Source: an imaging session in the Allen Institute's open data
# Somatostatin-labelled cells that take turns: a majority for strong patterns, a handful for the empty screen

Halfway through this session, the moving stripes that a mouse had been watching gave way to six minutes of plain grey. Most of the active somatostatin (Sst) interneurons imaged in its primary visual cortex fell quiet, as expected of cells known for liking large, strong patterns. Six cells carrying the same genetic label did the opposite. They burst repeatedly through the grey period and shut down again under strong stripes.

The majority held surprises too. Sst cells are often pictured as averaging their neighbours' activity into a blanket of inhibition. These cells had distinct individual preferences, built up their responses each at its own pace, and shared a weakness for one direction of motion, which drove them only half as well as its opposite.

## The circuit and the experiment

Other work has established that Sst cells inhibit the dendrites of pyramidal neurons and draw much of their excitation from nearby pyramidal neurons, through synapses that strengthen with repeated firing. They also inhibit other interneurons, including the VIP cells that inhibit them in return. In visual cortex, VIP cells favour faint gratings and Sst cells strong ones (Millman et al. 2020, PMC7591255).

A 103-day-old male mouse, with the calcium indicator GCaMP6f in its Sst cells, watched drifting gratings for about an hour without a task. It was free to run on a disc and ran 63% of the time. Each grating lasted two seconds, moved in one of eight directions and was followed by one second of grey. Two blocks varied contrast from 5% to 80% at a drift rate of one cycle per second (1 Hz). Two varied drift rate from 1 to 15 Hz at 80% contrast. There were 1,092 gratings and 28 blank trials, and the listed onset times matched a light sensor on the screen to within 3 ms.

Seven imaging planes, 400 µm wide and 70 to 332 µm deep, held about 167 distinct cell bodies. An eighth, deeper plane held no usable cells. Ninety-two cells had activity that stood clear of the glow of surrounding fibres, counting cells seen in two planes only once. Of these, 73 were excited by slow, strong gratings and are called driven cells here. Six are the grey-screen cells. The other 13 were weakly active or had other preferences, including three that answered contrasts of 5% to 20% best and ignored slow gratings at 80%.

Unless stated otherwise, a driven cell's activity is given relative to its mean response to the 1 Hz, 80% grating during running. A grey-screen cell's activity is given relative to its mean over the long grey period.

## 1. Six cells work when the screen is empty

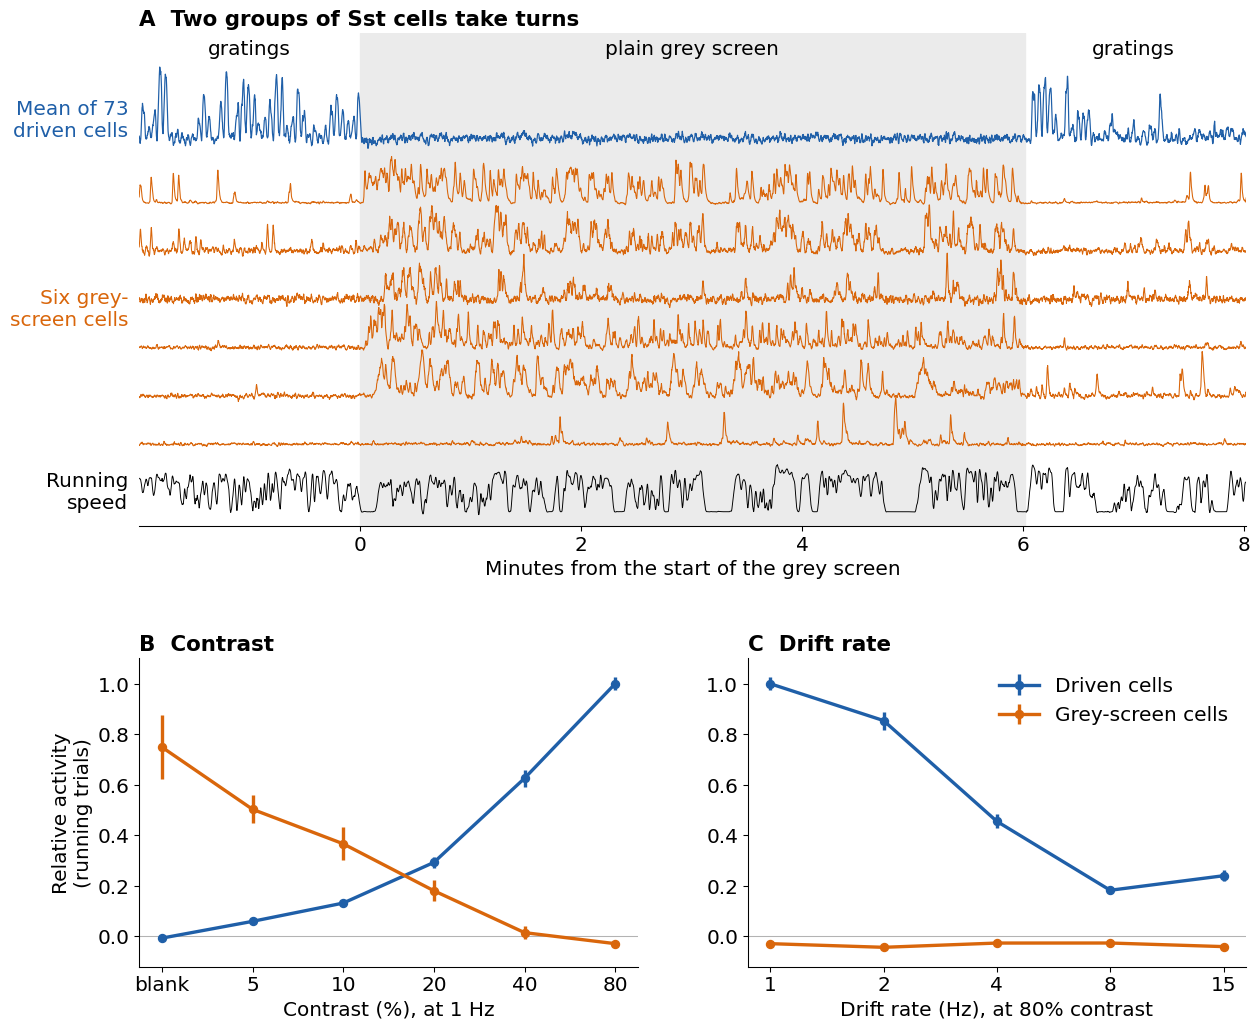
The six grey-screen cells were about 4 to 13 times more active during the long grey period than during the rest of the session (panel A). Slow, high-contrast gratings brought each of them down to about zero. Four lay at depths of 108 to 138 µm and two at 290 µm. The driven cells, meanwhile, idled at 3% of their grating response. None of the 73 showed clear calcium transients for even 1% of the grey period, whereas the six did so for 9% to 76% of it.

The suppression belongs to the cells themselves. Even with the surrounding glow left in, their signal averaged over all the 80% gratings was only 4% to 17% of its grey-screen level. Nor are they copies of one signal, since their bursts were only loosely shared, with pairwise correlations from −0.17 to 0.57.

They also differed in what running did to them. On the grey screen, four were clearly tied to running and fell to a third of their running level or less when the mouse stood. A fifth leaned the same way. The sixth, one of the deep pair, was about four times more active at rest.

Suppression by gratings is unusual for the class. In a survey of molecularly identified interneurons, Sst cells that responded to gratings were almost exclusively excited by them (Bugeon et al. 2022, PMC9279161). Activity during running combined with suppression by contrast is better known from VIP cells. The six may be an Sst subtype that receives a steady, state-dependent drive together with strong visual inhibition. They may also be other neurons, because this mouse line labels some cells of other types, though the documented strays are parvalbumin cells, at 6% to 10% of those labelled (Hu et al. 2013, PMC3857604). Their identity cannot be settled here.

## 2. The two groups are not a simple see-saw

Along the contrast scale the groups look like mirror images (panel B above). During running, the driven cells gave 6%, 13%, 29% and 63% of their full response at contrasts of 5%, 10%, 20% and 40%. Seventy of the 73 responded best at 80%. The grey-screen cells fell from 75% on blank trials to 37% at 10% contrast, and to about zero at 40%. They had therefore lost half their activity at a contrast that barely stirred the majority. This average hides one exception. Faint gratings drifting in one oblique direction excited one of the six to about three times its grey-screen level, and only higher contrasts shut it down.

The obvious explanation is that the majority inhibits the minority, although Sst cells are thought rarely to inhibit one another. Drift rate also argues against this being the whole story (panel C). The driven cells preferred slow motion, falling to 85% at 2 Hz, 46% at 4 Hz and 18% at 8 Hz. Yet the grey-screen cells were completely suppressed at every rate. Three of them were nearly silent throughout these high-contrast blocks, so the fair test is the two that were often active as a grating began. On trials that recruited the majority about equally, these two kept 31% of their grey-screen level under slow, faint gratings and only 1% under fast, strong ones.

Whatever silences these cells is thus sensitive to faint patterns and keeps up with fast ones. Parvalbumin interneurons, which receive direct thalamic input, are one candidate, though they are thought to inhibit Sst cells only weakly. A loss of excitation from neurons that are themselves suppressed by contrast would look the same.

A few driven cells broke the slow-motion rule. Twelve responded significantly more at 15 Hz than at 8 Hz. In five of them the 15 Hz response averaged 100% of the 1 Hz response, with a valley of 31% at 4 Hz. All eight cells that showed this upturn in the first drift-rate block showed it again in the second. In four of the five, direction tuning at 15 Hz bore little relation to tuning at slow rates, which hints at a separate input. However, a 15 Hz cycle occupies only four screen frames, so these cells may have been answering flicker from the display.

## 3. Slow gratings leave a longer silence behind

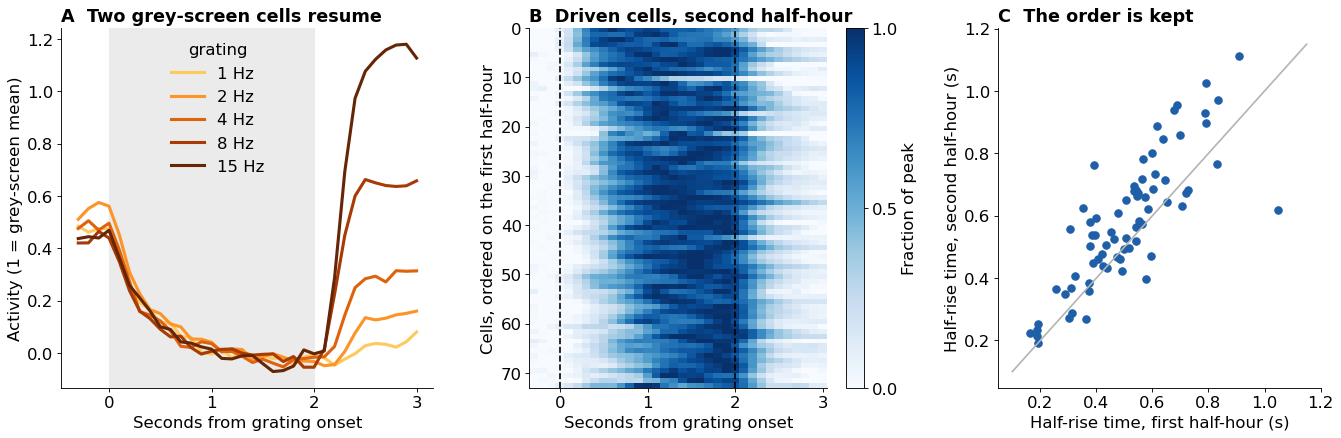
The same two grey-screen cells, more than 400 µm apart, revealed a difference between drift rates only after the gratings had ended (panel A). Both were equally silent during every drift rate. After a 15 Hz grating they resumed within about 0.2 seconds, and in the rest of the one-second gap they averaged 112% of their grey-screen level. The corresponding figures were 64% after 8 Hz, 29% after 4 Hz, 13% after 2 Hz and 3% after 1 Hz.

Seen alone, this would pass for an offset response tuned to fast motion. It did not exceed the 145% that the same cells reached on blank trials, so release from suppression is the simpler reading. The ordering appeared in both drift-rate blocks and held when only trials with sustained running were compared. The cell that preferred rest showed a weaker version, recovering to 6% after 1 Hz and 42% after 15 Hz. The other three hardly recovered at all between the gratings of these blocks, remaining below 10% of their grey-screen level.

One guess is that there are two brakes. A fast one acts during any strong pattern, and a slow one, perhaps through GABA-B receptors, builds up during slow motion. The driven cells, which favour slow gratings, are a tempting source, but the evidence is thin. Among gratings of the same contrast and rate, and allowing for running, a larger response in the majority predicted only slightly weaker recovery of the six (rank correlation −0.12). And a slow grating of 20% contrast, which drove the majority little more than a 15 Hz grating did, let the two cells recover to just 13%.

## 4. The driven cells build up at different speeds

For its better directions, the median driven cell took 0.52 seconds to reach half its peak. The quickest took 0.18 seconds and the slowest 0.94 (panels B and C above). Cells largely kept their places in this order, with a rank correlation of 0.82 between the two halves of the session and about 0.7 between 1 Hz and 2 Hz gratings. They differed more in how fast they climbed than in when they began, since about nine in ten were already above baseline 0.2 to 0.4 seconds into the grating.

The 15 cells in the two shallowest planes tended to lead, with a median of 0.34 seconds against 0.55 for the rest, although there was no steady gradient with depth. The indicator slows all these times and may account for part of the order, because cells that were brighter at rest rose somewhat more slowly (rank correlation 0.36). A cell's rise time was unrelated, however, both to the size of its response and to how quickly its signal decayed.

Once active, the cells stayed on. In 65 of the 73, the signal was higher in the last half-second of the grating than between 0.4 and 0.9 seconds. It halved within about 0.3 seconds of the grating's end, and no driven cell gave an extra burst when a slow, strong grating stopped. The return of gratings after six minutes of grey brought no marked overshoot either. The first six effective gratings gave 92% to 119% of the usual running response.

A gradual build-up is what strengthening excitatory synapses should produce, and cells with different synapses would climb at different rates. If the calcium signal reflects firing, inhibition of pyramidal dendrites grows over the first second of a stimulus, with the slower cells supplying an increasing share.

## 5. Running nearly triples the visual response

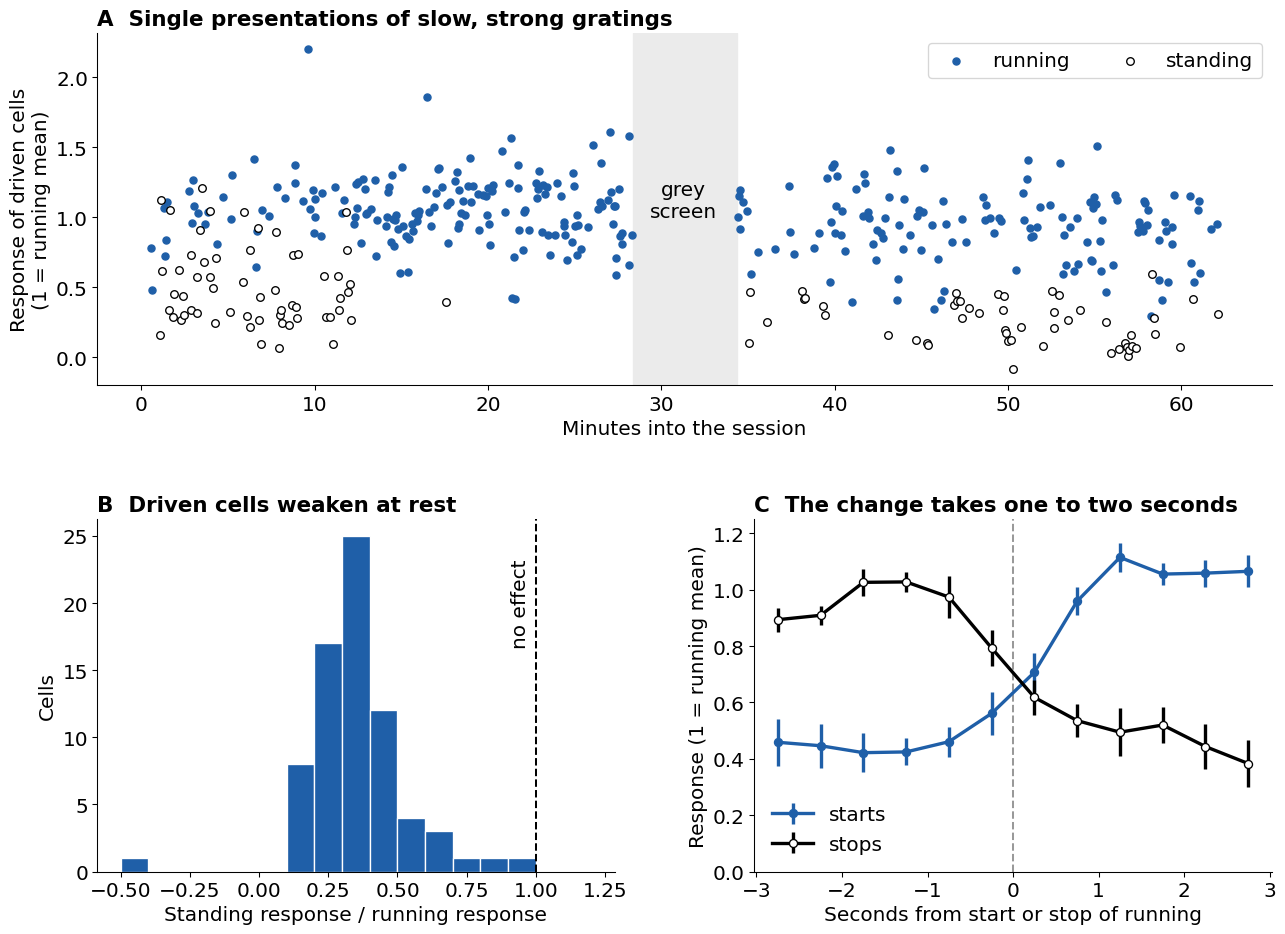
When the mouse stood still, slow gratings of 40% or 80% contrast evoked only 35% of the response that the same gratings evoked during running. This compares 109 standing trials with 299 running trials. All 73 driven cells were weaker at rest, 71 of them significantly, and 63 lost more than half their response (panel B). The middle half of the cells retained 26% to 43%, regardless of depth.

Running alone did nothing detectable to this population. On the grey screen it sat at 3% whether the mouse ran or stood, which also argues against brain movement as the cause. The gain followed behaviour closely (panel C). It was complete within about 1.5 seconds of a start, and it fell as the mouse slowed, with most of it gone a second after a stop. Pace mattered little as long as the mouse kept moving. Early in the session, even a walk of 5 to 15 cm/s gave the full effect.

The resting state changed over the hour (panel A). Standing responses halved from 47% in the first half, nearly all from its opening 12 minutes, to 24% in the second. Running responses slipped only from 105% to 93%. Fading of the indicator would have weakened running and standing responses alike. Declining arousal is a likelier cause, but no pupil measurements were available to test it.

Running is known to enhance Sst responses to large stimuli (Pakan et al. 2016, PMC5030095; Dipoppa et al. 2018, PMC5946730). The latter study also found that running raised activity in most Sst cells on a grey screen. Here that was clear only among the grey-screen cells, although sparse firing in the others could have been missed. The probable mechanism is stronger pyramidal input during running, aided by acetylcholine, acting on cells that otherwise sit below threshold.

## 6. The population shares one weak direction

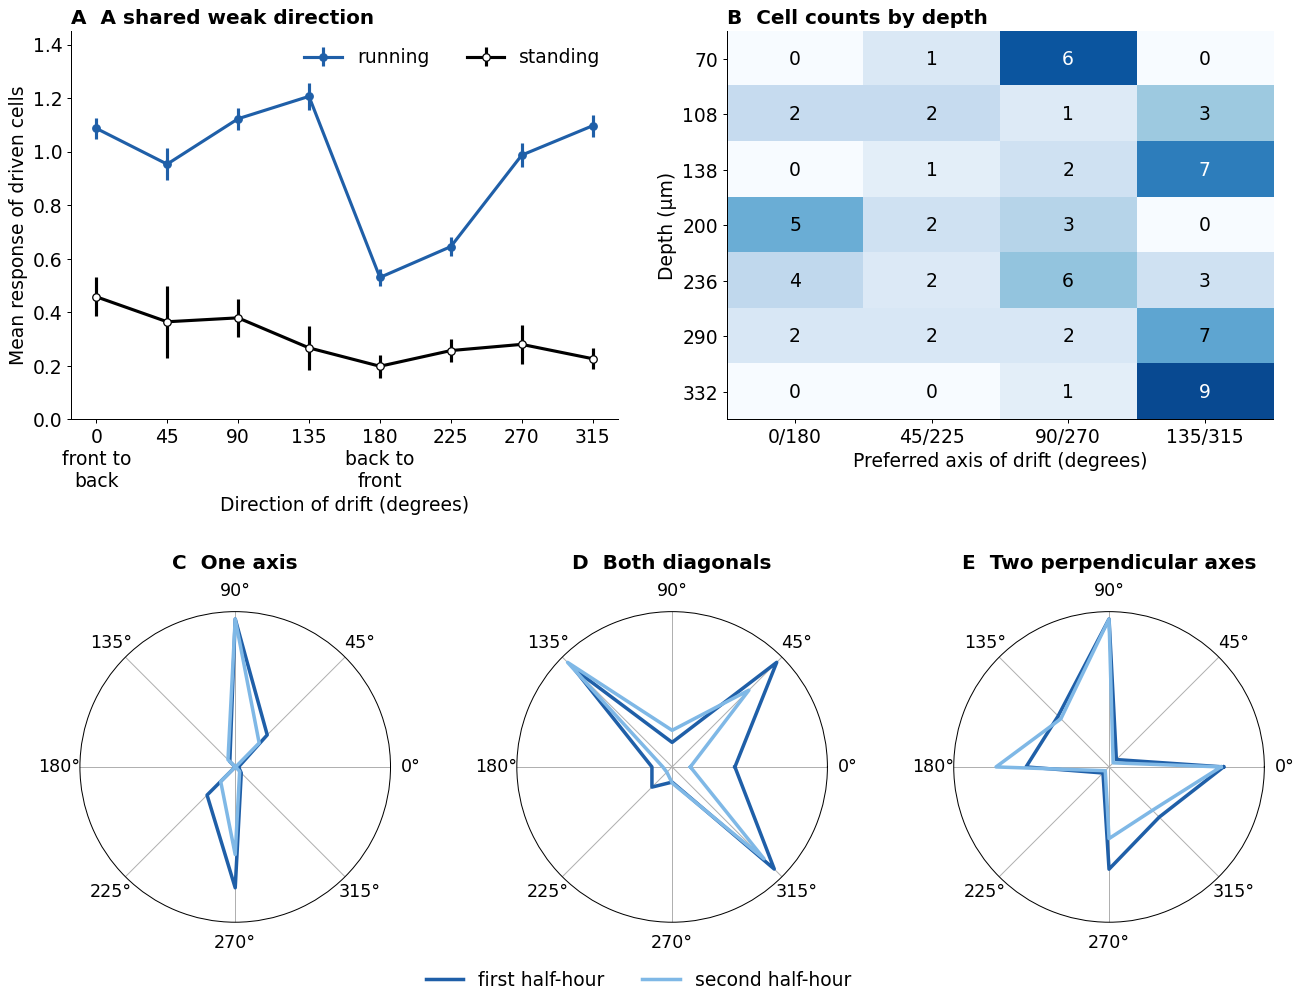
Averaging many differently tuned cells should give a flat curve. This population had a deep notch (panel A). Gratings drifting at 180°, which is back-to-front motion if the convention of earlier Allen Institute work holds here, evoked 53% of the reference response. The opposite direction evoked 109%. Seventy of the 73 cells responded less to back-to-front than to front-to-back motion. Fourteen had front-to-back as their best direction and none had back-to-front. The neighbouring direction, 225°, was also weak, at 65%.

The notch appeared at every depth, in both halves of the session, in the surrounding fibres and in the dim cells left out of the main count. Running speed does not explain it, since the mouse averaged 30 and 32 cm/s for the two opposed directions. The imbalance also persisted at rest, at 20% against 46%, though on few trials. Eye movements could not be checked. The imbalance was even larger at 4 Hz, however, when the stripes moved at 100 degrees per second and should have been hard for the eyes to follow. It disappeared only at 15 Hz.

Millman and colleagues, imaging Sst cells in layer 4, found that front-to-back motion gave the largest average response during running, but that other directions drove the population strongly too. A lean towards front-to-back thus has a precedent, while so deep a notch may belong to this patch of cortex or to this animal. It probably reflects a bias in the excitatory input that the cells share. Back-to-front motion opposes the visual flow produced by running forward, so a tempting guess is that such motion escapes some dendritic inhibition. It could equally be that less excitation is simply being matched by less inhibition.

## 7. Individual cells are selective, and some prefer two axes

All 73 driven cells distinguished between directions, and their tuning curves were nearly identical in the two halves of the session (median correlation 0.94). On trials not used to choose its best direction, the median cell gave 71% of its best response to the opposite direction and 37% to perpendicular motion, differences that the indicator may exaggerate. The pattern across cells, learned from the first half, identified which of the eight directions was shown on 91% of running trials with slow, high-contrast gratings in the second half. Chance is 12.5%.

Some cells had the familiar single axis (panel C). Thirteen responded to two perpendicular axes significantly more than to either axis in between, giving cross-shaped or three-pointed curves (panels D and E). Nine favoured the diagonals and four the horizontal and vertical. Shuffled trials produced no such cells. Of 14 candidates picked from the first half alone, 13 kept the shape in the second. An even average over all neighbours cannot produce these curves. They suggest that a few differently tuned groups of pyramidal neurons dominate a cell's input, although two overlapping cells could mimic one in some cases.

Preferences were also grouped by depth (panel B). At 70 µm, six of seven driven cells preferred up-and-down motion. At 332 µm, nine of ten preferred the same diagonal. These cells were spread over more than 350 µm, and grouping this strong never arose in 5,000 shuffles of depth. The surrounding fibres leaned the same way but only about half as strongly, which makes contamination an unlikely cause. But four of the shallow cells rose and fell together from trial to trial and may share one input, the dim cells did not clearly follow the pattern, and each depth was sampled only once. Weak clustering of tuning is known among mouse pyramidal neurons, but it spans tens of micrometres and runs in vertical columns (Ringach et al. 2016, PMC4974656). A preference shared across a whole plane would be something different, and needs testing in other animals.

## What this circuit appears to do

In this one mouse, Sst activity was greatest when three conditions met: high contrast, slow motion and a running animal. It then built up over about a second, faster in some cells than in others, and carried precise information about direction. When the pattern disappeared, a small second group took over, mostly during running. If those cells are true Sst interneurons, an empty scene changes which cells supply this inhibition, and an average over the whole class would hide the exchange. Their targets, and the effect of either group on pyramidal neurons, were not recorded.

